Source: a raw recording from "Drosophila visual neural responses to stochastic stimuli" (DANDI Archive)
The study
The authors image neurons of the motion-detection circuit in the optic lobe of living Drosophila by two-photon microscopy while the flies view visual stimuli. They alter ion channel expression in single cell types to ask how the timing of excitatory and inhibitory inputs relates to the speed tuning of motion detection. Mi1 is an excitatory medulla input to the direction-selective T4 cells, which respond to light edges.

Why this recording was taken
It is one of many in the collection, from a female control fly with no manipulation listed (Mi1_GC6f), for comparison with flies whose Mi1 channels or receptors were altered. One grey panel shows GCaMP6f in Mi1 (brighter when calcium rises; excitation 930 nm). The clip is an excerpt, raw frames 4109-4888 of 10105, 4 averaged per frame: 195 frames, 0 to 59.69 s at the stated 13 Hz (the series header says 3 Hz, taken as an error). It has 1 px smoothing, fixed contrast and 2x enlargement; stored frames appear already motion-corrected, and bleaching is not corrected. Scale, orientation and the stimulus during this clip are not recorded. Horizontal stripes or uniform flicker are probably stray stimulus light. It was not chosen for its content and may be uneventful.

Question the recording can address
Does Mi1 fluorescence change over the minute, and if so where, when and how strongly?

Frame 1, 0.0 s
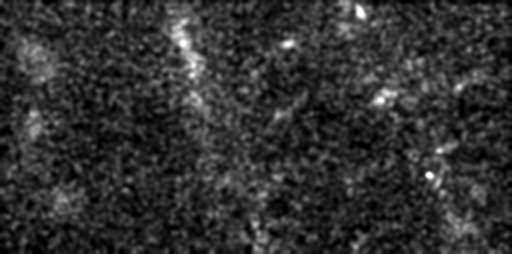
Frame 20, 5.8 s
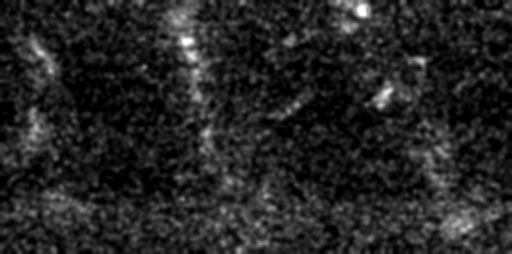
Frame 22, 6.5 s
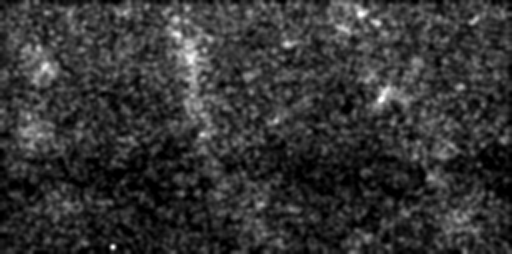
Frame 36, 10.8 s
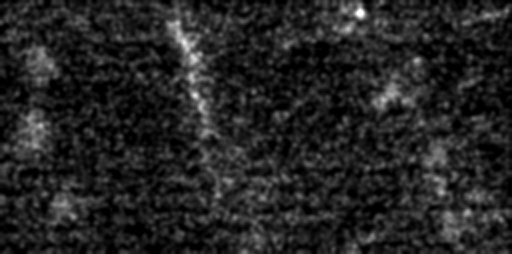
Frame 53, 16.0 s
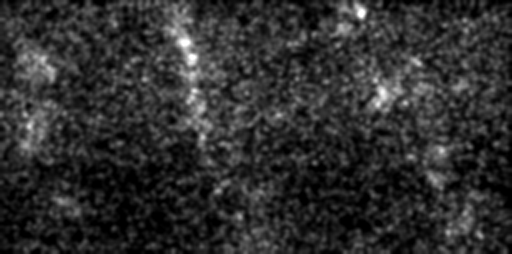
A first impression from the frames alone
Stray light alternates between fine striping and broad haze in blocks of about 5 s, which may be a hidden stimulus schedule. Seen: the haze has two forms, and in the sampled frames they alternate. Fine regular stripes appear at 1.5-4.9, 10.8-15.1, 22.2-25.5, 32.3-35.7, 40.9-45.8 (weak at the end) and 52.6-54.5 s. Broad haze or wide dark bands appear at 0.0, 5.8-10.2, 16.0-20.3, 25.8-30.5, 36.6-40.6, 47.7-51.1 and 56.0-59.7 s. The switches at 25.5-25.8 and 40.6-40.9 s are tightly bracketed, and a cycle of roughly 10 s fits all the others. The notes treat stray light as irregular. Inference: the display alternated between two conditions, for example a steady grey and a slower random flicker. If so, the missing stimulus timing can be partly recovered from the movie, and Mi1 calcium can be averaged by block. About 5 s per block is also a natural design at 13 Hz, which weakly supports that rate over 3 Hz.

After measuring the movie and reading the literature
Leaked display light reveals the hidden stimulus timetable
In all six recordings opened, light leaking from the fly's visual display switches every 5 seconds between what looks like steady grey and random flicker, and five of the six share one timetable, so much of the unrecorded stimulus timing can be read from the movie's background.

The cause could not be checked against the stimulus table or the unaveraged frames, and the source paper could not be opened. What follows is read from pixels.

Mi1 neurons signal brightening to the fly's motion detectors. To interpret their calcium one must know what the fly saw, and this clip does not say. The first reader proposed that the background haze hides a schedule. It does.

In this movie stripes and broad haze alternate in 12 of 12 switches, 5.0 s apart, with 3 of 195 frames misclassified. Mean background is equal in the two states, but frame-to-frame variation is over three times larger in the haze. The change adds about equally to dark and fairly bright pixels, though less clearly in the brightest 3%. All 6 of 6 movies alternate with a 10 s cycle.

One movie starts at raw frame 1 and gives the key: darkness, eight flashes, then the blocks. Stripes appear only where background is about half-way between the dark and bright levels, never in the flashes. A mirror display makes grey by fast switching, so stripes plausibly mean grey; the display type is not recorded.

Two tests go further. Five of six movies share one timetable: counted from the first grey onset, blocks in four later files fall on whole cycles to within 0.008 cycle, which random phases matched in 0 of 4000 simulations. The nAchR-RNAi file does not fit. And the flicker recurs between flies. Two repeated segments every six cycles predict 12 block pairs among four movies; all 12 exceed the 99th percentile of 252 unpredicted pairs and 10 exceed their maximum. Some of those pairs suggested the rule, so this is not a fully independent test. Electronics, motion correction, 4-frame averaging or calcium cannot place the same random light in different flies.

So the haze is very probably the stimulus, grey alternating with random flicker. Two-level flicker is less certain: a small stripe peak remains inside flicker blocks (ratio 0.97-2.02, against 9-28 in grey) and hold times vary between movies from 32.5 to 44 ms. Block, flash and stripe periods favour 13 Hz over 3 Hz if the intended values were round.

The biology here is quiet. Mi1 fluorescence in this clip does not differ between blocks beyond a few percent overall (+0.4%), although small regions are weakly tested. The same measure finds grey-onset responses in 5 of 5 cycles of the nAchR-RNAi fly, one animal, so nothing is claimed about genotype.

The nearest opened paper, PMC7515906, treats stimulus bleed-through as contamination to be filtered out. What is left is practical: block times and part of the stimulus can be recovered from archived pixels. It is a useful artefact, not a new property of Mi1.

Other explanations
- Electronic or scanner interference: about 2%. Against: absent in full-on and off flashes and it cannot repeat a random sequence between flies (12 of 12 predicted pairs).
- Motion correction, 4-frame averaging or excerpting: under 1%. All are constant within the clip. Averaging weakens stripes and mixes flicker levels but cannot make 10 s blocks locked across files cut at different raw frames. Excerpting hides the start in 5 of 6 files.
- Calcium or out-of-focus fluorescence: under 2% as the cause. Row changes over tens of ms are too fast for GCaMP6f (established knowledge). Calcium does contaminate the background of rec_15982838 and rec_15982902 (inferred), though their blocks are still classified with 10 of 195 errors each.
- Irregular stray light: rejected, 6 of 6 movies are periodic.
- Flicker with many grey levels: about 15%; small residual stripe peak in flicker blocks.
- Moving or patterned stimulus instead of whole-field flicker: about 3%; background swings by tens of percent from frame to frame, but the spatial layout on the display cannot be seen.

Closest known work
- PMC7515906 (opened), nearest: Drosophila two-photon set-up with filters that stop detectable stimulus light bleeding into the detectors. Same: the leak is a known contaminant. Differs: it removes the leak and, in the passages read, does not use it as a timing record. What is left as new is only the recovery of this dataset's schedule from the leak.
- PMC8371135 (opened in passages): fly two-photon imaging with a DLP projector at 300 Hz and ternary noise. Same kind of method; timing came from saved time stamps.
- PMC8458445 (opened in passages): mirror devices make grey levels by binary time modulation. Explains stripes in grey; optics, not neural imaging.
- PMC10082110 (not opened; listed): temporal and other properties of DLP projectors.
No paper recovering a schedule from two-photon bleed-through turned up in the 10 searches allowed, which is weak evidence of absence.

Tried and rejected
- Mi1 by block in this movie: flicker minus grey +0.4%, no more than circular shifts give (fraction 0.37). One of 15 regions exceeded |t|=2 (-3.0%, t=-3.35), about what chance allows. An injected 10% change gave t above 3 in 13 of 15 regions but only 1.5 and 2.6 in two small ones, so small regions are weakly tested. Grey onset raised Mi1 in 4 of 5 cycles by small, scattered amounts (-9 to +16%): no claim.
- The same measure finds visible responses elsewhere: 5 of 5 grey onsets (+53 to +118%) in rec_15982902 and flash transients in rec_15983045. Other movies are mixed: grey onset 0/6 up in rec_15982838, 4/5 in rec_15982658, 2/6 in rec_15983018, 0/2 in rec_15983045. With one fly per genotype apart from controls, no genotype claim is made.
- Mi1 against background luminance: dropped, because calcium leaks into the background of some movies and grey blocks give similar correlations.
- Searches that failed: no repeat inside any one clip by frame means; whole-clip shift of this movie against rec_15982658, r 0.13, since only 2 of 6 blocks match. The match of rec_15982838 block 40 was missed with a narrow lag range (0.38) and found at a wider one (0.82 at lag -11); the unpredicted pairs had the same wider range.
- rec_15982902 forced onto the common timetable: worst error 0.28 cycle, rejected.
- Exact flicker update rate: not claimed, as fits vary by movie.

